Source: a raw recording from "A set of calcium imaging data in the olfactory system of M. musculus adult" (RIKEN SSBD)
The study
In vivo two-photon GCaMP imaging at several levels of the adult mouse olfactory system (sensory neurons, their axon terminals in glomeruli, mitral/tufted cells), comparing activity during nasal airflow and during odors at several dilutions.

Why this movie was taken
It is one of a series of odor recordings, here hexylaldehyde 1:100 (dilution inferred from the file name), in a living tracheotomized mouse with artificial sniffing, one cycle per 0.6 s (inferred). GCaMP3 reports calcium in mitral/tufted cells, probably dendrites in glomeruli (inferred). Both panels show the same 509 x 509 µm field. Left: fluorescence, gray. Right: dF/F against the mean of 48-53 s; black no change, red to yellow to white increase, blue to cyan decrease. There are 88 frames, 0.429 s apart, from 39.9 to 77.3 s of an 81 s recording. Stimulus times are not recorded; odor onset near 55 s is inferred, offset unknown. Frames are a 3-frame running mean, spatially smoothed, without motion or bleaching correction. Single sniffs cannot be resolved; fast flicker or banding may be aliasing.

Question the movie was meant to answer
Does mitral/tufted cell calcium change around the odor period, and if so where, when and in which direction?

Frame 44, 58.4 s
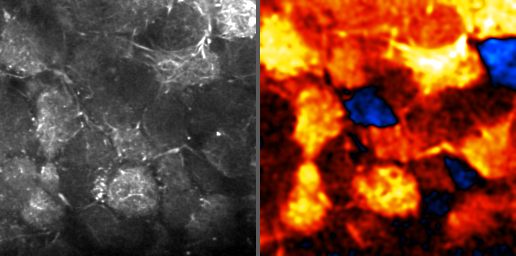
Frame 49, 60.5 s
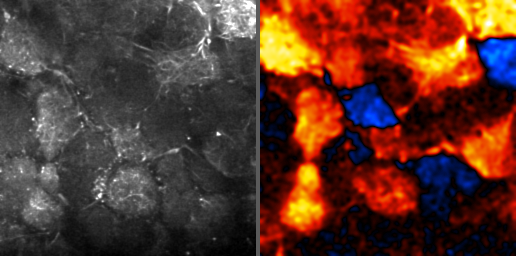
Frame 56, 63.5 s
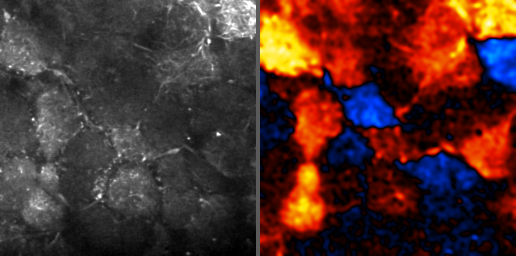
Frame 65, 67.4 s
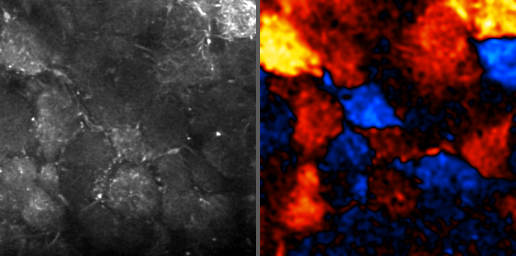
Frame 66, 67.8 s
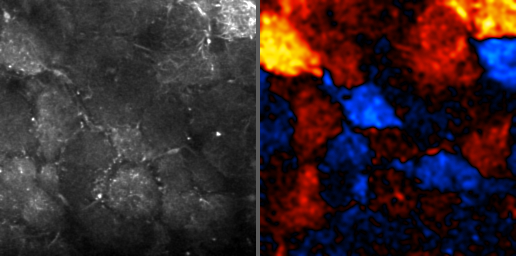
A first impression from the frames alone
The late responder is weakly suppressed during the odor period before it switches on. The notes call this glomerulus quiet. In the frames, its territory is already a separate patch below baseline at 58.0-58.4 s. It joins the low area at 60.1-61.0 s, stays speckled low, returns to about baseline by 67.8 s, then jumps to a strong, compact rise at 68.3 s that holds for several seconds. Mitral/tufted tufts that go from suppressed to excited as neighbours lose drive fit release from inhibition, rebound, or sensory neurons freed from antagonism or depolarization block. The sequence is seen; the mechanism is inference. The notes report that two repeat trials share the switch-on time.

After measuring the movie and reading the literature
Glomerulus weakly silenced during odor, then sniff-locked afterwards
In three of three repeats in one mouse brain field, one small input station of the smell center dips slightly and loses a faint sniff-like rhythm while the odor is on, then becomes strongly active with that rhythm as responses elsewhere end; the cause is untested.

What is untested comes first: this is one glomerulus in one field, with one odor, strength and duration. Dilutions, durations, sensory-axon imaging and drugs, which any mechanism needs, are not available.

What is seen holds in 3 of 3 trials. The late-responding glomerulus is not quiet during the odor. It drops below baseline from about 58 s and settles at -6%, -6% and -9%, against baseline wander under 1%. Neighbour subtraction never removes the dip, but in trials 1 and 2 its size shrinks with the weight chosen; in trial 3 the surround is above baseline, so leakage cannot explain it. Bleaching and drift do not explain it. It then rises to +65-69% with half-times of 68.05-68.17 s, near the fall of odor-driven glomeruli. The first reader's sequence is confirmed.

The scan cannot resolve sniffs, but a 0.6 s cycle should alias to 0.66 Hz. A weak ripple there before odor disappears during odor and returns about five times larger. Its phase shifts across scan rows in the direction expected of a fast rhythm in 15 of 15 tests, some weak and of varying size. The running mean does not create it in surrogates. So the dip includes loss of sniff-linked activity, and the rise is not purely tonic. Two limits: a more deeply suppressed glomerulus also loses its ripple, and only two of five odor-driven glomeruli have ripples this large.

The mechanism is only partly supported. At 69-72 s no other suppressed area rises, and three other suppressed glomeruli stay low in 0 of 9 trials rising; but at 73-77 s a lower-right neighbour also rises and a top-right one recovers. Rise times do not track neighbours' fall times across trials, though the averaging blurs timing. I favour a sensitive glomerulus silenced by strong odor and recruited by residual weak odor, about 40%, over release from inhibition, about 30%, and sensory-neuron block or recovery, about 18%. Missing onset response counts against the first. Non-monotonic M/T glomeruli are common in awake mice, and suppression is often shared with the input.

The nearest paper opened, PMC3578271, reports offset responses in 2% of responding glomerular regions and rebound firing in inhibited neurons. What is left as new is the loss and larger return of the sniff-like ripple in one glomerulus. The source paper was not readable and may plot these traces.

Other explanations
1. Release from lateral inhibition or rebound, about 30%. For: the rise is within about 1 s of neighbours' fall; a lower-right neighbour dips to -0.08 and -0.01 in trials 1 and 2 (mean 62-66.6 s) and also rises later (+0.07, +0.36 at 73-77 s; in trial 3 it goes from +0.28 to +0.63), and a top-right one recovers slowly from about -0.36 to about -0.1 without passing baseline. Against: at 69-72 s no other tile below -0.04 jumps by more than 0.15 in trials 1 and 2, nor in trial 3 (58-80 suppressed tiles per trial; the 4 that jump all lie in or at the edge of this glomerulus); the central, upper and upper-right suppressed glomeruli do not rise, 0 of 9 glomerulus-trials. The order of rise times across trials (68.11, 68.17, 68.05) does not follow neighbours' fall times (lower-left 67.57, 67.62, 67.75), which speaks against tight coupling, but n=3 and the 3-frame mean blurs timing. A tonic intrinsic rebound alone does not fit the ripple; release that unmasks sniff-linked input does.

2. Sensory-neuron block, inverse agonism or adaptation followed by recovery, about 18%. Needs axon imaging. Antagonism in the mixture sense has no evidence with one odor.

3. Airflow or valve change, or a late-arriving component, about 8%.

4. Fixed latency from onset, about 3%; only one duration.

5. Artefact: about 1% for the rise; about 10% for the dip's size (scatter weight, blood absorption). No usable static reference was found.

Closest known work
Nearest opened: PMC3578271 (passages): two-photon imaging; of 91 responding glomerular regions 87% ON, 11% INHIBITED, 2% OFF; OFF cells follow odor offset at three durations; 4 of 7 odor-inhibited neurons showed rebound firing. Same: inhibition, rebound, offset rise. Differs: dye-loaded juxtaglomerular cells and neuropil, not M/T-specific GCaMP. Left as new: loss of the sniff-like ripple in the odor and its larger return, in the same glomerulus; not seen in the passages read.

PMC11908152 (passages): nearly half of M/T glomeruli in awake mice rise then fall with concentration. Gives the favoured mechanism; a concentration series, not offset timing.

PMC8059884 (passages): suppressive M/T calcium is nearly always accompanied by suppressed glutamate input; offset excitation not seen in the passages read.

PMC6397952 (passages): M/T cells preferring concentration increments or decrements; spikes, stepwise changes.

PMC3610170 (passages): apparent offset responses from sniff bursts in awake mice; sniffing here is artificial (inferred).

PMC7335155 (passages): mixture antagonism in sensory neurons. PMC4219419 (opened, no matching passages). PMC5719977 (opened, only a reference to Patterson 2013). PMC3761593, Patterson 2013, odor afterimage: not in the open collection, a lead only.

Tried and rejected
Scatter as sole cause of the dip: not sufficient, though dip size in trials 1 and 2 depends on the weight. Bleaching: flat baseline. Drift: at most 0.5 px. Bright dot as static reference: changes up to 14%, inconsistent between trials, not usable. Claim that only this glomerulus rises: narrowed, true at 69-72 s but not at 73-77 s, when a lower-right neighbour rises too and a top-right one recovers toward baseline. Claim that its ripple matches odor-driven glomeruli in general: narrowed to two of five measured. Ripple loss as special to it: rejected. Dip depth across trials against neighbour activity: n=3, not used. Could the processing make it? The 3-frame mean blurs timing by about 0.4 s and cuts this ripple to 0.19 of its size, but surrogates with the same mean do not make the peak. The 88-frame excerpt stops at 77.3 s, so return to baseline is unseen. The undeducted detector offset can shrink dF/F but not reverse its sign; the clipped colour scale was avoided by using the gray panel.

